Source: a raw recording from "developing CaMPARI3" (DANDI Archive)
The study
CaMPARI is a fluorescent calcium sensor that violet light converts permanently from green to red while calcium is high. It also dims reversibly when it binds calcium (opposite sign to GCaMP). The authors expressed CaMPARI1 and candidate variants in mice with viral vectors and compared them by two-photon imaging of the living visual cortex.

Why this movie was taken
It is one of many recordings for comparing variants. Mouse phpV16-1 (P60) expresses CaMPARI1 variant 16 after retro-orbital injection of a PHP.N-capsid virus. Visual cortex, 90 µm deep by the recording's name, 950 nm excitation, during visual stimulation (type and timing not stored). Left: fluorescence, fixed contrast. Right: same area, fall below each pixel's 85th percentile in this clip, in noise units (1 black, 10 white), so dimming appears white. 150 frames, 0.4 s apart, 0 to 59.6 s, each averaging 12 raw frames; smoothed in time and space, more strongly in space at right. Crop of 172x172 from 512x512 pixels; crop and excerpt were chosen using the authors' traces, so not a random sample. No scale; orientation may be rotated or mirrored. Motion and bleaching are uncorrected. Faint flickering mottle is noise; tissue movement, bleaching, stray light or vessel shadows can also show.

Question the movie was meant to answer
Does this variant's fluorescence change during the recording, and if so where, when and how reversibly?

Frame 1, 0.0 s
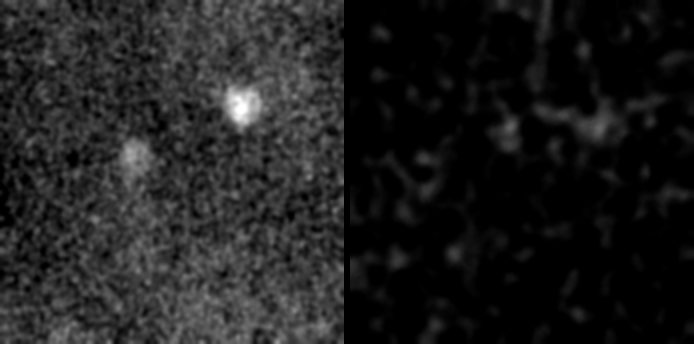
The movie samples upper visual cortex in a living mouse, where a virus has made cells, probably mostly neurons given the PHP.N capsid, express CaMPARI1 variant 16. At 90 µm, likely in layer 1 or near its border with layer 2, cell bodies are sparse among dendrites and axons, and this field fits: two rounded somata, one much brighter, stand above a dim, grainy background that probably includes unresolved labelled processes. Their brightness difference could reflect expression, focal depth or resting calcium, so it cannot be read as activity.

When a neuron fires, calcium enters through voltage-gated channels; in CaMPARI, calcium-loaded calmodulin binds its partner peptide and shifts the chromophore toward a dimmer state. Pumps and exchangers then clear calcium, and green fluorescence should recover. Permanent conversion needs violet light, which is not mentioned here, so the test is of reversible dimming during visual stimulation.

At this moment the cells look close to their bright, presumably low-calcium state. The dimming map is mostly dark, with only weak patches along the brighter soma's lower edge, on thin strands and between the somata. The edge patch could be slight tissue displacement as easily as calcium, and one frame cannot separate them.

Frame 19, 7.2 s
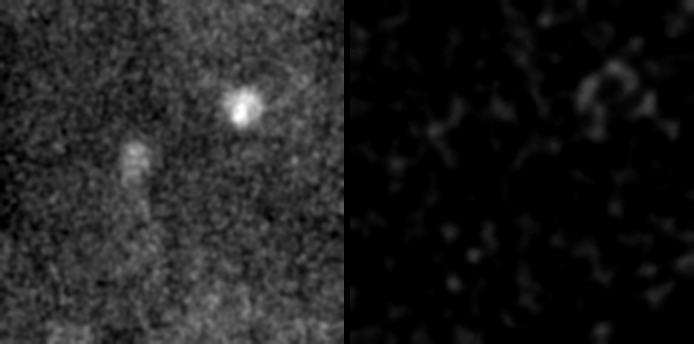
Neither soma shows a clear calcium response over these seven seconds. The brighter soma carries a weak, diffuse dimming signal that is most evident at 0.8 to 2.8 s and nearly gone by 4.8 s. A small calcium rise and clearance could take that long, but the tissue around the cell brightens by about as much over the same seconds, and relative to that surround the soma hardly changes. A change shared with the tissue, such as a slight shift or focus change, therefore fits better. The dimmer cell, if anything, looks slightly clearer by 6 to 7.2 s, the opposite of what calcium binding should do to CaMPARI. Either these cells fired little, or the calcium that entered was too little for this variant to report above noise.

By 6.8 s a faint partial ring appears, centred off the brighter soma and along its upper side, and it persists at 7.2 s while the soma loses roughly 6% of its fluorescence. Cytoplasmic dimming around a nucleus could form a ring, but this offset fits a slight tissue shift or noise better. The dimmer cell's more elongated outline, with a faint strand below it, possibly a dendrite, could likewise come from a small change in focal plane.

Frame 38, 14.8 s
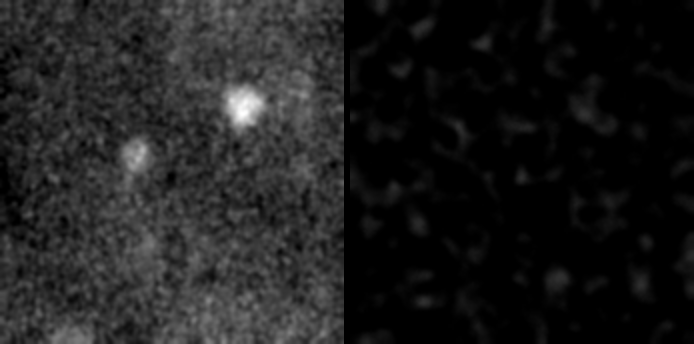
Both cells remain near their bright, presumably low-calcium state, and neither shows a calcium response above noise through 14.8 s. The ring near the brighter soma is gone by 8.4 s. Its brief appearance, off-centre position and lack of a trailing decay weaken the case for cytoplasmic calcium and favour noise or a small tissue shift. Faint patches touch this soma again from about 11 to 14.8 s, but they change shape from frame to frame and are no stronger than the mottle elsewhere, while its fluorescence holds steady.

The dimmer cell's outline is rounder again, so its earlier elongation was probably focus or noise rather than a change in the cell. A third rounded profile, cut off by the lower edge, is clearer by 14.8 s and may be another labelled soma.

Steady fluorescence could mean few spikes, or calcium rises too small for this variant to report; without stimulus timing, these cannot be told apart.

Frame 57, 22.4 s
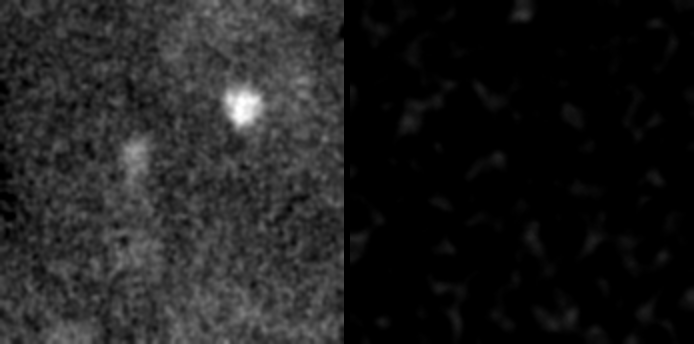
Neither main soma shows a convincing calcium response over this interval. The brighter cell holds its fluorescence through 22.4 s, and the patches that touched it earlier have not grown into a sustained dimming. The dimmer cell dips twice: by about a fifth at 16 s, recovering by about 17 s, and again at 22 to 22.4 s, when it looks fainter and less sharply bounded than at 14.8 s. That is the direction calcium binding would push CaMPARI. However, the first dip comes as the soma's outline slides toward its tapered extension, and the dimming signal stays within the surrounding mottle both times, so small changes in position or focus, or noise, explain them equally well.

The tapered extension is clear at 16 s, weak at 17 to 18 s, and visible again at 20 and 22.4 s, on the same side as before. I earlier put this elongation down to focus or noise; its return in the same place makes a real process, probably a proximal dendrite moving in and out of focus, more likely. A hazy patch farther along that line also recurs and could be its continuation or a separate out-of-focus cell.

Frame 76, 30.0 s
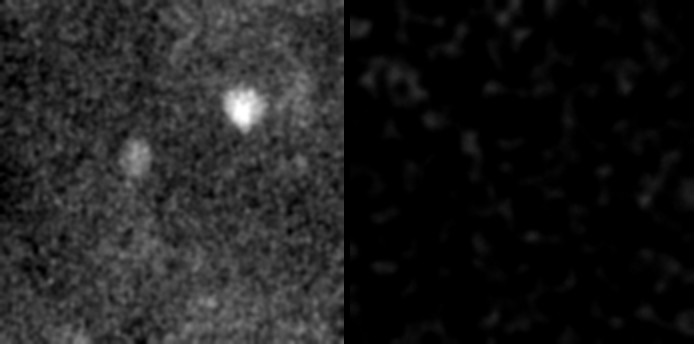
Neither soma shows a calcium response through 30 s, so halfway through the clip this variant has reported no clear, reversible dimming in these cells. The brighter cell goes the opposite way: from 22.4 s its fluorescence above the surrounding tissue averages about 7% more than in the first 16 s, and its clipped centre may hide part of the gain. Falling calcium would brighten CaMPARI, but so would a slow drift that brings the cell closer to focus, and the gain is gradual. The dimmer cell's slight fading at 22.4 s did not deepen into a sustained drop: the soma varies in outline from frame to frame and is compact and rounded again at 30 s, which favours focus change or noise over calcium binding.

Its tapered extension shows at 24.8, 27.6 and 28.8 s on the same side as before, then is hard to see at 30 s, still consistent with a proximal dendrite near the edge of focus.

At 30 s a faint ring-like patch appears away from any visible soma, which strengthens the view that the earlier ring was noise. The dimming map has fallen to its lowest level so far rather than risen, so bleaching has probably been slight.

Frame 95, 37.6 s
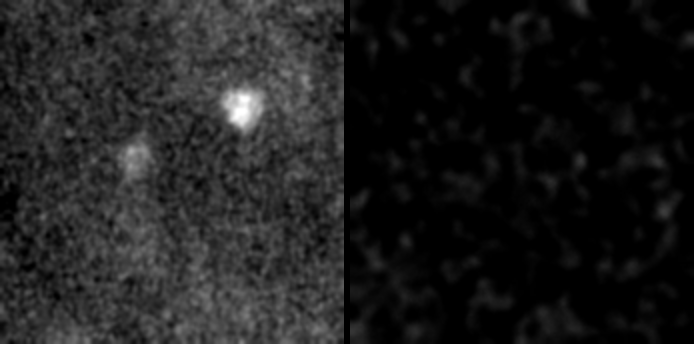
Neither main soma shows a convincing calcium response through 37.6 s. The brighter cell largely holds its fluorescence, with only small changes in its internal texture. The closest thing to a response is in the dimmer cell: by 36.4 to 36.8 s its soma has lost about 15% of its fluorescence above the surrounding tissue and a weak dimming patch overlaps it, as calcium binding would predict. The patch is not evident there at 35.2 s and has largely gone by 37.6 s, although the soma has regained only about half of the loss. That could be a small calcium rise being cleared, but a patch of similar strength appears away from the somata at 33.6 s, so noise or a focus change is at least as likely.

The dimmer cell's tapered process shows at 32.4 s and most clearly at 35.2 s, pointing toward the hazy patch, which is distinct at 31.2 and 33.6 s and diffuse by 37.6 s. This strengthens the proximal dendrite reading, although the haze may still be a separate out-of-focus cell.

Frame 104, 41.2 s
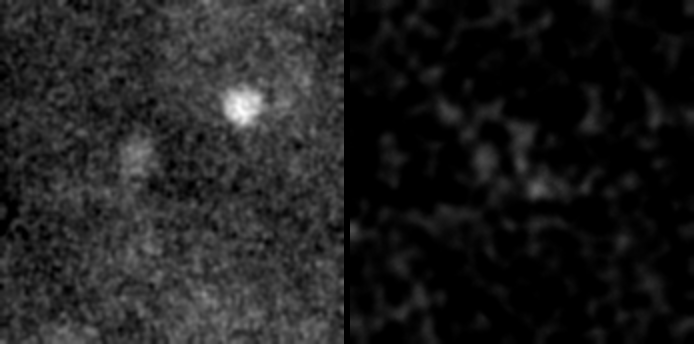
The dimmer cell may be starting a calcium rise, and by 40.8 s it is at its faintest so far, about a fifth below its level at 33 to 35.6 s. A faint dimming patch sits at its edge at 40 s, then overlaps the soma at 40.8 and 41.2 s as its fluorescence becomes fainter and more diffuse. The sign fits calcium-bound CaMPARI, but a slight focus change would also blur the cell, and temporal smoothing carries one fluctuation into neighbouring frames.

The brighter soma dims too, although it still stands out: it loses close to a tenth of its fluorescence around 39.2 s and remains low through 41.2 s. Its weak patch starts along the upper edge at 38.4 s, spreads over the upper body by 39.2 s and later overlaps the lower side. The tissue between the somata gives the strongest soma-sized dimming so far at 38.8 s, weakens by 40 s and reappears nearby by 41.2 s. Two cells and the tissue between them could dim together if a visual stimulus drove them all, with calcium rising in unresolved dendrites and axons. A tissue shift, or a vessel shadow over part of the area, would also couple them, so the shared timing does not single out calcium.

The dimmer cell's process is visible at 38.8 and 40 s, then fades by 41.2 s along with the soma, favouring a focus change without excluding calcium. Recovery is not yet visible.

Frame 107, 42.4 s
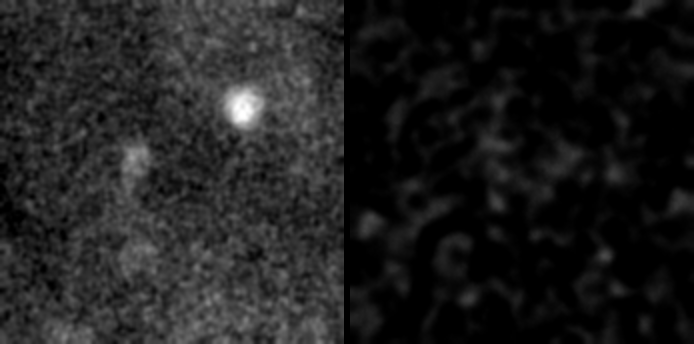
The dimmer cell's possible calcium rise only partly reverses. By 42 to 42.4 s its soma is compact and better defined again, and the dimming patch that covered it at 41.2 s has broken into fragments, mostly along its edges and beside its process. Its fluorescence, however, remains about 13% below the level at 33 to 35.6 s. Calcium clearance and release from CaMPARI could produce the partial recovery. The tapered process and the rounded hazy profile farther along that line also become clearer over the same interval, and structures sharpening together suggests that the tissue moved slightly back into focus. Calcium therefore remains possible but is not favoured.

The hazy profile's rounded form also makes a separate out-of-focus soma more likely than a continuing dendrite, although the ring-like dimming lies beside it rather than on it.

The brighter soma loses its weak patch and regains the fluorescence it lost around 39 s. Its dip therefore reversed within about 4 s, in step with the partial recovery of the dimmer cell, which again suggests a shared cause. Dimming between the somata fades and spreads without a stable shape, giving no convincing sign of calcium in dendrites or axons.

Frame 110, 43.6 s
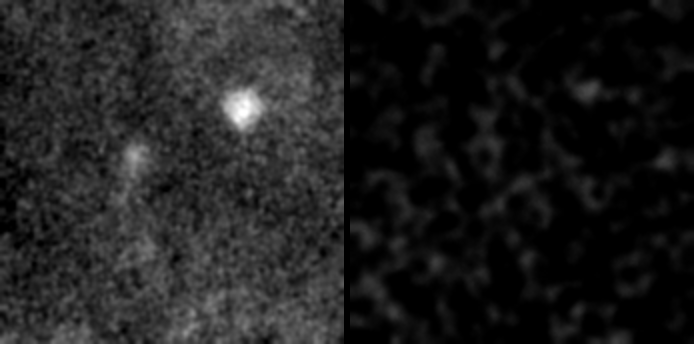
Neither soma shows a convincing calcium response over this interval, though the dimmer one stays low. The brighter cell gains a small dimming patch at 43.2 to 43.6 s, but only along its upper edge, while its body stays bright and sits very slightly lower. Calcium entering a soma should dim its cytoplasm more broadly, so a small tissue shift is the better explanation.

The dimmer cell is more ambiguous. Its partial recovery stalls, and from 42.8 to 43.6 s its fluorescence is again about 17% below its level at 33 to 35.6 s. Weak dimming along one flank at 42.4 to 43.2 s becomes a faint ring roughly centred on the soma at 43.6 s, as its outline narrows. Calcium-bound CaMPARI in cytoplasm around a nucleus could produce this, and a slow sensor could hold the signal for seconds. The ring is no stronger than the mottle, however, and similar rings appear away from somata. A slight focus change that trims the cell's edges fits at least as well.

The ring beside the hazy profile dissolves by 43.6 s, favouring noise. That profile also becomes less distinct, while the dimmer cell's process remains faintly visible.

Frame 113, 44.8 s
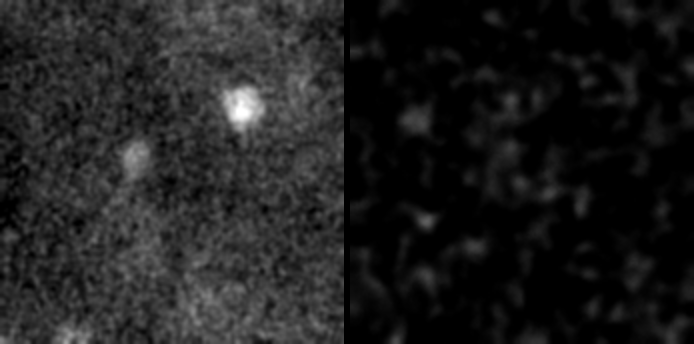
The dimmer cell begins to recover at the end of this interval, without giving a convincing calcium response. The faint ring over it persists at 44 s, then breaks up by 44.4 s as the soma becomes rounder and more even, and by 44.8 s it has regained most of the fluorescence missing since about 36.4 s. Calcium clearance could restore CaMPARI's fluorescence this way, but the ring never exceeded the mottle, and a cell whose whole outline fills out again is at least as well explained by a return toward focus. The brighter soma stays bright and loses most of the patch along its upper edge, which further favours a brief tissue shift there.

The strongest new dimming lies away from both somata. One patch overlaps the edge of the hazy profile, strongest at 44.4 s, as that profile blends into the background. An out-of-focus cell taking up calcium would dim, but so would one drifting farther from focus. Comparable patches arise where no cell is visible, so noise remains likely. The profile at the lower edge is more distinct at 44.8 s, consistent with another soma.

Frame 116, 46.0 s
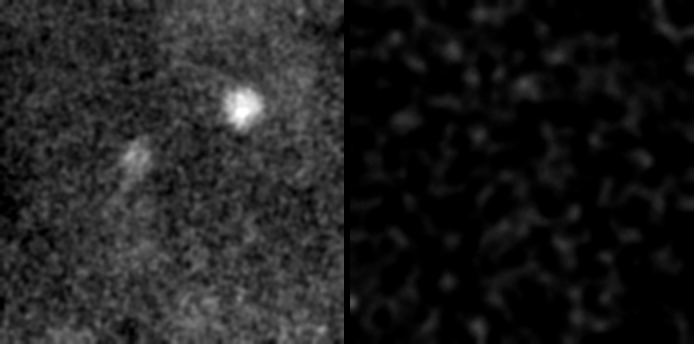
The dimmer cell completes its recovery: by 45.2 to 45.6 s its fluorescence is back at the level of 33 to 35.6 s, ending about 8 s of low signal that began near 36.4 s. A drop of some 14%, reversed over seconds, is the size and sign a CaMPARI1 variant could give; in mouse visual cortex the median peak response of CaMPARI1 neurons is a fall of about 10% (PMC9871923). However, the cell's tapered process sharpens at the same moment into a thin strand continuous with the soma, then weakens at 46 s as the soma dims slightly again. A soma and process brightening together fit a return toward focus at least as well as calcium clearance. The strand slants away from the hazy profile here, so it may not be the extension seen pointing toward it before.

Dimming away from the somata subsides. The patch at the hazy profile's edge is nearly gone by 45.2 s, while stronger ones farther out, where no cell is visible, fade by 46 s. The hazy profile does not clearly brighten as its patch goes, so noise remains the better reading there. The profile at the lower edge becomes less distinct, without clear dimming above the mottle. The brighter soma stays bright and compact, with no dimming over its body.

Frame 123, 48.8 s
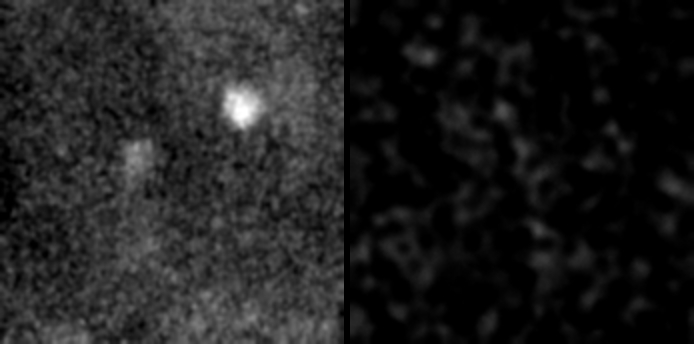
Neither soma shows a convincing calcium response from 46 to 48.8 s. The brighter cell keeps its fluorescence and has no sustained dimming over its body. The dimmer cell looks slightly fainter and squarer at 48.8 s, while weak dimming reaches its edge. That is the sign expected of calcium-bound CaMPARI, but the overlap is no stronger than the mottle, and a focus change would do the same.

The clearer dimming builds in the tissue beside the dimmer cell: separate spots at 48 s become a loose chain between the two somata by 48.8 s. Calcium in an unresolved dendrite or axon could produce such a line, but no labelled process is visible there, so a vessel shadow, tissue shift or aligned noise remains as likely. A patch away from any cell fades after 46.8 s.

The dimmer cell's tapered extension slants away at 46 s but points more directly toward the haze from 46.8 s, so it may be more than one structure, or partly noise.

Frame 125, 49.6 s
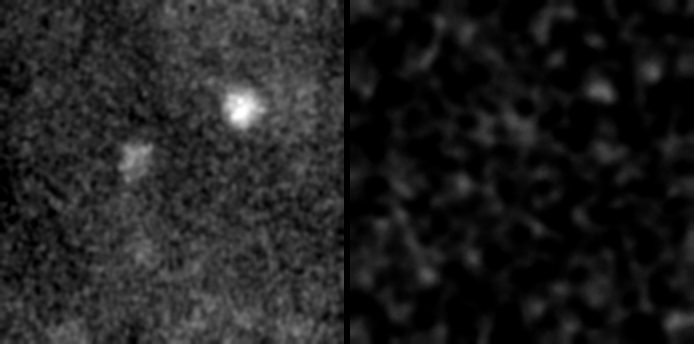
The dimmer cell shows no developing calcium response: its soma is better defined and brighter again at 49.6 s, and the weak dimming at its edge has moved off its body. Calcium release from CaMPARI could restore fluorescence, but the hazy profile also becomes more compact, so a slight return toward focus fits better.

The brighter soma stays bright overall, while a dimming patch appears on its upper edge at 49.2 s and strengthens by 49.6 s. The cell sits lower by about a twentieth of its diameter at that moment. The same edge dimmed at 43.2 to 43.6 s as the cell sat slightly lower, so a repeated small tissue shift is more likely than calcium, which should dim the cytoplasm more widely.

The chain between the somata breaks up by 49.2 s, but a patch of it near the dimmer cell remains and is stronger at 49.6 s. Calcium in a dendrite or axon there stays possible, although no labelled process is visible. A new oblique streak forms beyond the dimmer cell by 49.6 s; no labelled process is visible along it either, so an unresolved neurite, tissue movement or aligned noise remain possible.

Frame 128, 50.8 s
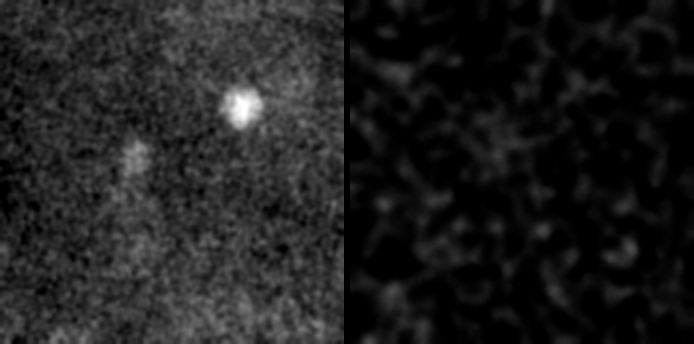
The brighter soma shows no calcium response. The dimming on its upper edge weakens from 50 s and is largely gone by 50.8 s, while its body stays bright and looks rounder and fuller. Calcium clearance would restore CaMPARI's fluorescence, but dimming confined to a rim that darkened before still fits a brief tissue shift better.

The dimmer soma looks narrower and fainter by 50.8 s, as faint, diffuse dimming reaches its flank. Calcium could cause this, but the hazy profile also loses its compact shape and spreads, so focus drift or noise is at least as likely.

The oblique streak breaks into spots by 50 s, arguing against sustained activity in a neurite. The patch beside the dimmer cell, left over from the chain between the somata, peaks at 50 s, then weakens and spreads. No labelled process is visible there, so its source remains unresolved.

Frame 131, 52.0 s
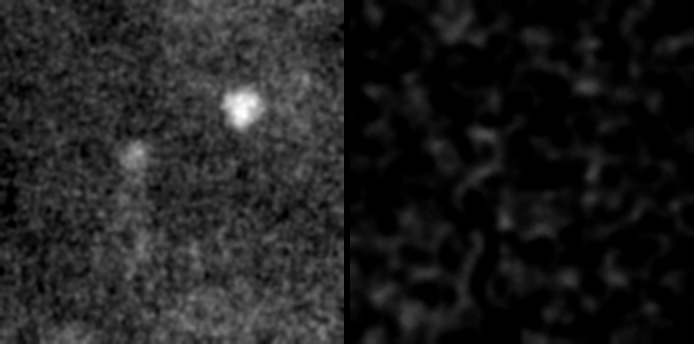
The dimmer cell shows the interval's most organised dimming, but it lies around the soma more than across it, so a calcium response remains unconvincing. A patch appears on its flank at 51.2 s, spreads along its upper edge by 51.6 s and becomes a broken ring by 52 s, while the soma changes from elongated to small and round. Calcium-bound CaMPARI in perinuclear cytoplasm could form a ring, but the soma's centre stays visible as its margins fade, which a shift in focus or position explains more simply.

A faint strand also emerges between this soma and the hazy profile by 51.6 to 52 s, while the haze narrows along the same line. This revives the possibility of a dendrite in a changing focal plane, although the haze may be a separate cell.

The brighter soma stays bright; weak dimming returns only at its upper edge from 51.6 s, again favouring a small tissue shift.

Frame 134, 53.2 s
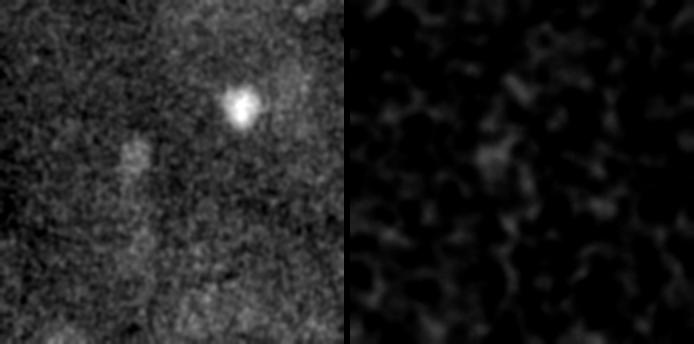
The dimmer cell now gives one of its better candidates for a calcium response, though a weak one. Dimming that lay around its soma at 52 to 52.4 s extends over the cell body by 52.8 s and strengthens by 53.2 s, as the soma becomes fainter and more even. Calcium-bound CaMPARI throughout the cytoplasm would dim the cell this way, and filling in across the body fits calcium better than the earlier broken ring did. However, the signal remains low on the noise scale, the soma also looks broader and softer, as defocus would make it, and the strand toward the hazy profile fades along with it. Recovery is not yet visible.

A wavy line of dimming runs beside that strand rather than on it, so it does not show calcium in a dendrite. The brighter soma stays bright and loses the weak patch at its upper edge. Its stability argues against a large focus change across the field, but a small one could still affect a cell near the edge of focus.

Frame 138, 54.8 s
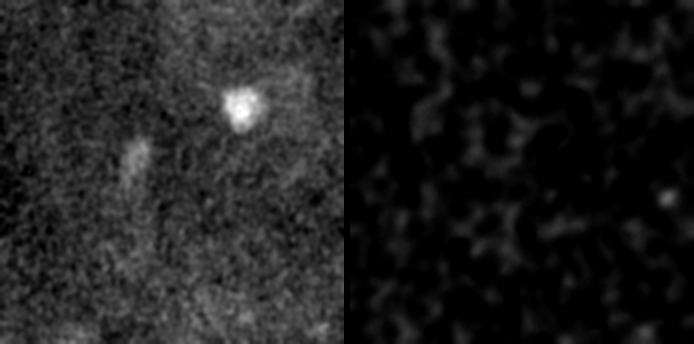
The dimmer cell's candidate calcium response reverses, but the evidence for it stays weak. Dimming over its soma peaks around 53.2 to 53.6 s, weakens and spreads at 54 s, and leaves the centre by 54.4 s as the cell brightens. Calcium clearance and release from CaMPARI could produce such a recovery. Dimming across the body lasted only about 1 to 1.5 s, however, a duration that temporal smoothing may have lengthened. Purified CaMPARI1 releases calcium at about 0.29 per second, a time constant near 3.4 s (PMC6202339), so unless variant 16 or body temperature makes release much faster, recovery within about a second is quicker than expected.

The soma also narrows and tilts as it brightens, and the remaining dimming forms a broken ring around its upper end, partly outside the cell. That fits a shift in focus or position at least as well. The hazy profile does not sharpen with it, so a shared return to focus is not evident, although structures at different depths could differ.

A stronger dimming spot appears by 54.8 s where no cell is visible, so the soma's signal was within the noise range. The brighter soma stays bright without dimming.

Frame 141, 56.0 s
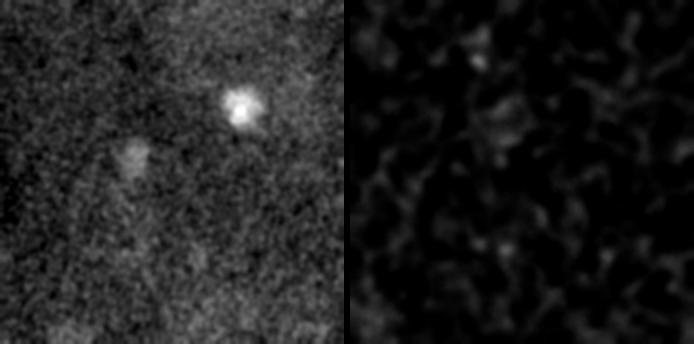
Neither soma shows a convincing calcium response from 54.8 to 56 s. The dimmer cell changes from a tilted, elongated outline to a short, compact one. Over the same interval, the broken ring around its upper end contracts by 55.2 s and becomes a filled patch by 56 s. That patch lies mostly beyond the soma's upper end, with only its fringe near the cell, and the soma's centre does not dim clearly. Calcium-bound CaMPARI should darken the cytoplasm, so a small shift in position or focus, or noise, fits better. The cell's lower extension also fades as the soma shortens, without a dimming signal that follows it.

Spots of similar or greater strength come and go where no cell is visible. The one seen at 54.8 s is gone by 55.6 s, while another strengthens elsewhere. The brighter soma stays bright. A faint strand reaching it at 54.8 to 55.2 s may be a neurite, but it becomes indistinct by 56 s.

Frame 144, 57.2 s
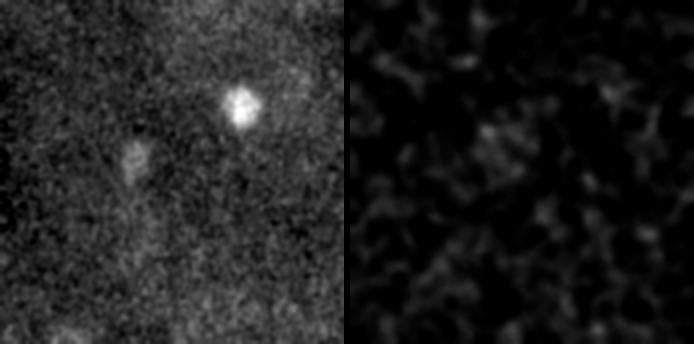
Neither soma shows a convincing calcium response from 56 to 57.2 s. The patch beyond the dimmer cell's upper end becomes a ring at 56.4 s, breaks into spots by 56.8 s and spreads down along the cell's flank by 57.2 s. Most of it still lies in the space between the somata, where no cell is visible. A ring centred off the soma does not match calcium-bound CaMPARI in that cell's cytoplasm. A small displacement, noise or an unresolved neurite remains possible.

The dimmer soma lengthens and regains a tapered lower end, with a slightly darker centre from 56.8 s. CaMPARI sensors are usually kept out of the nucleus, so this could be a rim of labelled cytoplasm coming into focus. The centre does not match the dimming signal, so calcium is not needed to explain it. The brighter soma stays bright, with only weak dimming beside one edge at 57.2 s.

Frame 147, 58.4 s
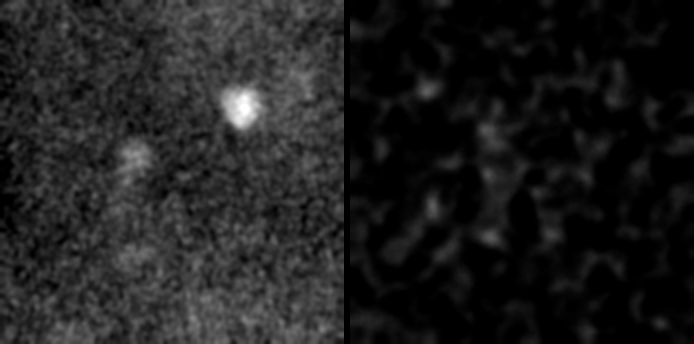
Neither soma shows a convincing calcium response as the recording nears its end. The dimming beside the dimmer cell pulls in from the space between the somata and, by 57.6 to 58 s, leaves two spots, one at the cell's upper end and one at its lower flank. The centre is largely spared while the soma becomes shorter and rounder. Calcium-bound CaMPARI should dim the cytoplasm more evenly, so a small shift in focus or position that trims the cell's ends fits better, though noise could also contribute.

By 58.4 s, fainter dimming extends from the lower spot to the edge of the hazy profile. Calcium in the suspected dendrite could give this line, but it runs slightly beside the tapered extension, and spots of similar strength appear where no cell is visible. The hazy profile becomes more compact from 58 s, again suggesting a separate out-of-focus soma. A dimming spot touches its upper edge by 58.4 s, but it is no stronger than spots elsewhere and does not cover the profile.

The brighter soma stays bright; the weak patch beside it now lies outside the cell.

